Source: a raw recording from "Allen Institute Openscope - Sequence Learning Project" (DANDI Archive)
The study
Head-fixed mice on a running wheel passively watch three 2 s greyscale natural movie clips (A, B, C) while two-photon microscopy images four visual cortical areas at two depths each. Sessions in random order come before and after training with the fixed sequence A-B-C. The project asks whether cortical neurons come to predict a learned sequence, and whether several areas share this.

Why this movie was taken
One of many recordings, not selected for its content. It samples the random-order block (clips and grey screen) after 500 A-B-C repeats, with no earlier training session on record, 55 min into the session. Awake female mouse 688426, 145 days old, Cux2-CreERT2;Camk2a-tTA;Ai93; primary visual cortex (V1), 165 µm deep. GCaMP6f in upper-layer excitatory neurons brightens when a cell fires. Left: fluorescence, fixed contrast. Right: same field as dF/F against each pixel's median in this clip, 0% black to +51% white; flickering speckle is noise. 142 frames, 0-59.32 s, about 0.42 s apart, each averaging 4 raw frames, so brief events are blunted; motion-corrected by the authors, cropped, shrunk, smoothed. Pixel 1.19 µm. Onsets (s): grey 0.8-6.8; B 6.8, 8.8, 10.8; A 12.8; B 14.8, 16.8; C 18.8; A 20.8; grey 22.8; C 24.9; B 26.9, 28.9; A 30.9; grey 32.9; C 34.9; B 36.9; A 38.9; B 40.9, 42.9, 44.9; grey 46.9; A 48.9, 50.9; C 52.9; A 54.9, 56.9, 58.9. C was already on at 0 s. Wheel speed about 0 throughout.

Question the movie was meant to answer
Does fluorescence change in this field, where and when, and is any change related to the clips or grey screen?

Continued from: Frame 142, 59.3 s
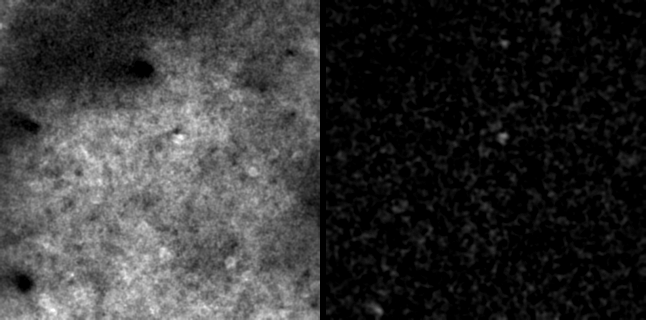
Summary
In layer 2/3 of V1, pyramidal neurons integrate visual and local input under strong inhibition, so few are expected to spike at once. Each burst admits calcium, GCaMP6f brightens, and the signal fades as calcium is cleared. Here activity was sparse, passing between scattered somata in clips and grey alike, with most bursts over within about a second.

Grey began with single cells firing in turn, and several became co-active at 6.7 s. In the first five Bs a lower neuron near the side edge fired 1.6-1.8 s in (8.4, 10.5, 12.6, 16.4, 18.5 s) and an upper one saturated about 2 s after onset (8.8, 10.9, 13.0, 16.8, 18.9 s). Neither fired in the last six Bs. There a central neuron signalled 1.4-1.8 s in every time, strongest at 28.6 s, and another fired about 1 s in at 27.8, 29.9, 37.9 and 43.8 s. A neuron beside the small central vessel burst early in A at 13.5, 39.5, 49.6, 51.7 and 57.6 s.

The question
Yes, with limits. Fluorescence changes mostly in single somata, and part of it follows the clips. The vessel neuron fired 0.6-1.1 s into five of eight fully sampled As, after B, grey or A, and was silent in those at 20.8, 30.9 and 54.9 s. A lower-edge neuron fired about 1.1-1.3 s into most As, often weakly. B-locked cells were equally clear but changed between the first five and last six Bs. With clip labels shuffled, about one of 121 active sites would pass p < 0.01; sixteen did. C gave no reliable response. An edge neuron fired only in grey, but in just two of four grey stretches. In other work, V1 layer 2/3 cells answer a natural movie with sparse episodes, precise in time but variable in gain (PMC8397750), as here. One minute gives few repeats, neighbouring trials are not independent, and nothing demonstrates sequence prediction.

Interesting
First, the late-B cells changed after 18.9 s, though the upper and lower somata stayed in the plane. Confidence is high that their responses stopped, low on why: adaptation, arousal or a change of gaze. Eye and pupil video, with full-session B trials, would separate these.

Second, both As that followed C, the trained predecessor, left the vessel neuron silent and the lower-edge neuron weak. Reduced firing to an expected clip could do this, but an A after B at 30.9 s also failed. Confidence is very low; sorting all A trials by predecessor would test it.

Third, a spot about 8 µm across, smaller than a soma, lit in three As (14.3, 21.9, 49.2-50.1 s), and a branching process about 100 µm long lit at 21.5 s with no bright soma. Both are probably dendrites, either local events or branches of cells outside the plane. Volumetric imaging could trace them to their somata.

